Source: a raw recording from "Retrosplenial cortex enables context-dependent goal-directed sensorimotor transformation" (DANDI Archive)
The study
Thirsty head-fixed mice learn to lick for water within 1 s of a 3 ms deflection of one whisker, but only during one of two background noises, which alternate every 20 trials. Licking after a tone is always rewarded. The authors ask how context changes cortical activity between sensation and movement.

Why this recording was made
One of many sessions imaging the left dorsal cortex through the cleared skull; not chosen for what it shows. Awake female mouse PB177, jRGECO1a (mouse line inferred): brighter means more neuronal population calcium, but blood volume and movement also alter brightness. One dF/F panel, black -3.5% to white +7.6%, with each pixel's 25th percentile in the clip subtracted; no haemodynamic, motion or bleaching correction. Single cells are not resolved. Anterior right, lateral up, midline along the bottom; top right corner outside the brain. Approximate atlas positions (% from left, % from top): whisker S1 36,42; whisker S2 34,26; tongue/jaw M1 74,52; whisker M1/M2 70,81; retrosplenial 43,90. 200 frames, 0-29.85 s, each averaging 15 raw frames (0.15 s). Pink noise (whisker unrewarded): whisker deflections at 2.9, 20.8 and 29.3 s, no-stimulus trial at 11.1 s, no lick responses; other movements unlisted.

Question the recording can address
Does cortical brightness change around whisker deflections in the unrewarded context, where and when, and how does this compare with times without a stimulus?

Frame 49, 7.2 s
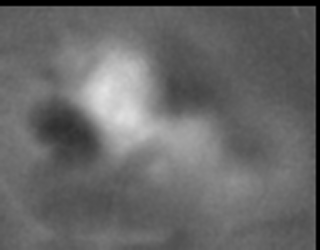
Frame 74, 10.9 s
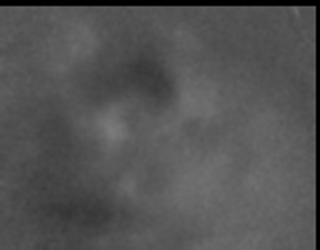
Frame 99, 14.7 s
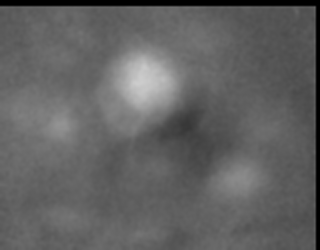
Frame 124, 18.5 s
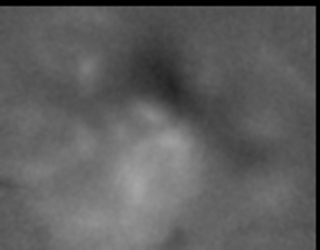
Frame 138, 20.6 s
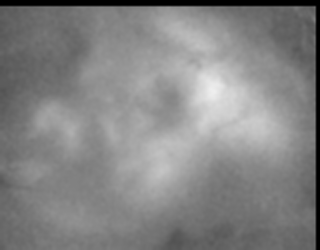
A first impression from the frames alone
One cortical module flips from bright to very dark to bright while its neighbour does the opposite. Seen: the round focus at 13.5 s occupies nearly the same territory that is deeply dark at 14.4 s and bright again at 14.7 s. The adjacent frontolateral band is near display maximum at 14.4 s and gone by 14.7 s. The boundary between them is sharp and reappears at 25.9 and 29.9 s. Inference: this resembles push-pull switching between neighbouring body representations, through lateral inhibition or alternating sensory and motor drive, rather than independent bouts. The notes describe the recurring band, but not that its dark partner is the burst module itself. Reversal within 0.3 s is too fast for blood volume alone.

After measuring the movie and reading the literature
Neighbouring cortex patches look like a see-saw, aren't
In one half-minute recording from a mouse's brain surface, a small patch of touch cortex really did go bright, dark and bright while its neighbour flared, but across the whole clip the two were weakly linked in the same direction, so that moment is no more see-saw-like than chance would give.

What could not be tested comes first: no face video, pupil, EEG, reference wavelength or interneuron recording was available, so neither lateral inhibition nor any other cause is tested. The test of opposition itself could be run, and came out against it.

The event is real, once, in one movie. A patch of lateral somatosensory cortex reads +5.6% at 13.5 s, -2.4% at 14.40 s and +4.2% one frame later, with 79% of the dark area inside the earlier bright one; the band beside it reads 5.9% at the dark frame. The border falls at x=173-179 in 5 of 5 frames profiled. Steps above 4% in a frame number 13 here and 0 in five other movies, one of them calcium-insensitive.

The see-saw is not there as a rule. The band peaked with the patch at baseline, and at 14.55 s both were bright. The patch was below zero at 2 of 14 band onsets, although it dipped to -1% or lower within 0.45 s of 5 of them. Across 200 frames the correlation is +0.20, positive in 36 of 36 ROI placements; opposed frames number 5 against 12.7 expected. The 3 s stretch around the event has r -0.52, but 72% of time-shifted traces contain one as low.

The first reader's proposed test, removing the global signal, gives -0.27. That is misleading: both areas help make the global signal, and an unrelated, time-shifted band gives -0.36. With a mean excluding both, the median is 0.06; planted antiphase is found at 0.5 SD or more, but not at 0.25 SD, so a weak see-saw is not excluded.

Could processing have made it? Subtracting each pixel's 25th percentile makes troughs look dark but cannot change a correlation or the swing. Averaging 15 raw frames blurs the order of events within 0.15 s; coarser bins leave r at 0.22. Choosing a few stills is what made chance opposition striking. Cropping to 30 s leaves state unsampled. Uncorrected blood signal raises shared correlation: tdTomato itself has r 0.90, so low coupling here may partly mean that fast signals are large.

The best description is two modules with weakly, positively linked bouts. Each has a frontal partner (0.72, 0.91), as in the paired barrel-motor activity of PMC5328594. What is left is an unusually weak coupling in 1 clip of 6, late in a session, against 0.76 in this mouse's other session. I found nothing of it in the source text read; its figures were not viewable.

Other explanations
1. Push-pull by lateral inhibition: about 4% as a rule, 5% as a brief regime near 12-15 s. For: mirrored values at f97, fixed border, window r -0.52. Against: movie-wide r positive; that window is as expected by chance (p 0.72); the global-regressed r is no more negative than unrelated signals give. The mechanism cannot be tested here (no interneuron recording).
2. Separate whisker and mouth movements or inputs driving each module: about 35%, compatible with the best explanation. For: paired sensorimotor layout (inferred). Against: no ordered alternation at onsets. Untested without face video.
3. Local slow-wave-like OFF-ON events in a drowsy mouse: about 30%, also compatible. For: bursts after focus troughs at f81, f97, f105; late in the session, no licks to the listed trials. Against: rise after troughs 3.89 vs 3.34 in surrogates, p 0.09; other troughs (f39, f73, f123, f157, f171) lack a burst. Untested without pupil or EEG.
4. Blood or motion for the 0.15 s reversal: about 3%. For: uncorrected data; f98 has a 0.36 px shift. Against: 6.6 points in a frame over a patch 50-60 px wide; tdTomato step at most 0.88%. Slow shared signal may well be vascular.
5. Hyperexcitable bursts in this mouse: about 5%. For: large steps. Against: 0 steps >4% in its other session.

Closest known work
Nearest opened: PMC5328594 (opened in part), widefield GCaMP in anaesthetised and awake mice. Same: barrel and motor cortex are co-active in spontaneous activity, as our focus and its frontal spot. Differs: no whisker versus tongue/jaw opposition in the passages read.
PMC13313688 (opened in part). Same data set, averaged seed correlations between these areas. Differs: no frame-by-frame bouts.
PMC10015011 (opened in part). Same: awake mouse cortex has local spontaneous wave events, power mainly 1-4 Hz. Differs: voltage imaging, no fixed module pair; sleepy periods had fewer complex local waves.
PMC9722264 (opened in part). Same: slow-wave-like activity can be rather local and occur in awake rest. Differs: not neighbouring modules.
PMC4923135, PMC6664052 (abstracts only). Same pitfall: global-signal regression can create spurious correlations. Differs: fMRI.
What is left as new: only that focus-band coupling is unusually weak in this 1 clip of 6; no general claim.

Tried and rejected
Global-mean regression as evidence for opposition: rejected; the shift-null p of 0.0 in a check shifted after regression and is misleading. The post hoc r -0.52 window: rejected, p 0.72. Low/high joint counts: fewer than chance at two thresholds. The count of strongly opposed frames (9 here, 0 in five others) was at first suggestive, but this movie's fluctuations are larger, and time-shifted traces give about twice as many (10 vs 20.2; 9 became 10 on re-running). Lagged and high-pass correlations: lowest -0.15. Bouts strictly independent: rejected, raw r p 0.01. Trough-rebound: p 0.09. Saturation and motion: rejected for the main reversal. The first planted test was a single draw and was weak in rec_16213795 (-0.14), so it was repeated 100 times for the main movie at three amplitudes. Segmentation failed at f115 and f200; those were not used. ROI placement was varied (36 pairs); in tdTomato 8 of 36 residual r are negative, so small negative values occur without calcium.

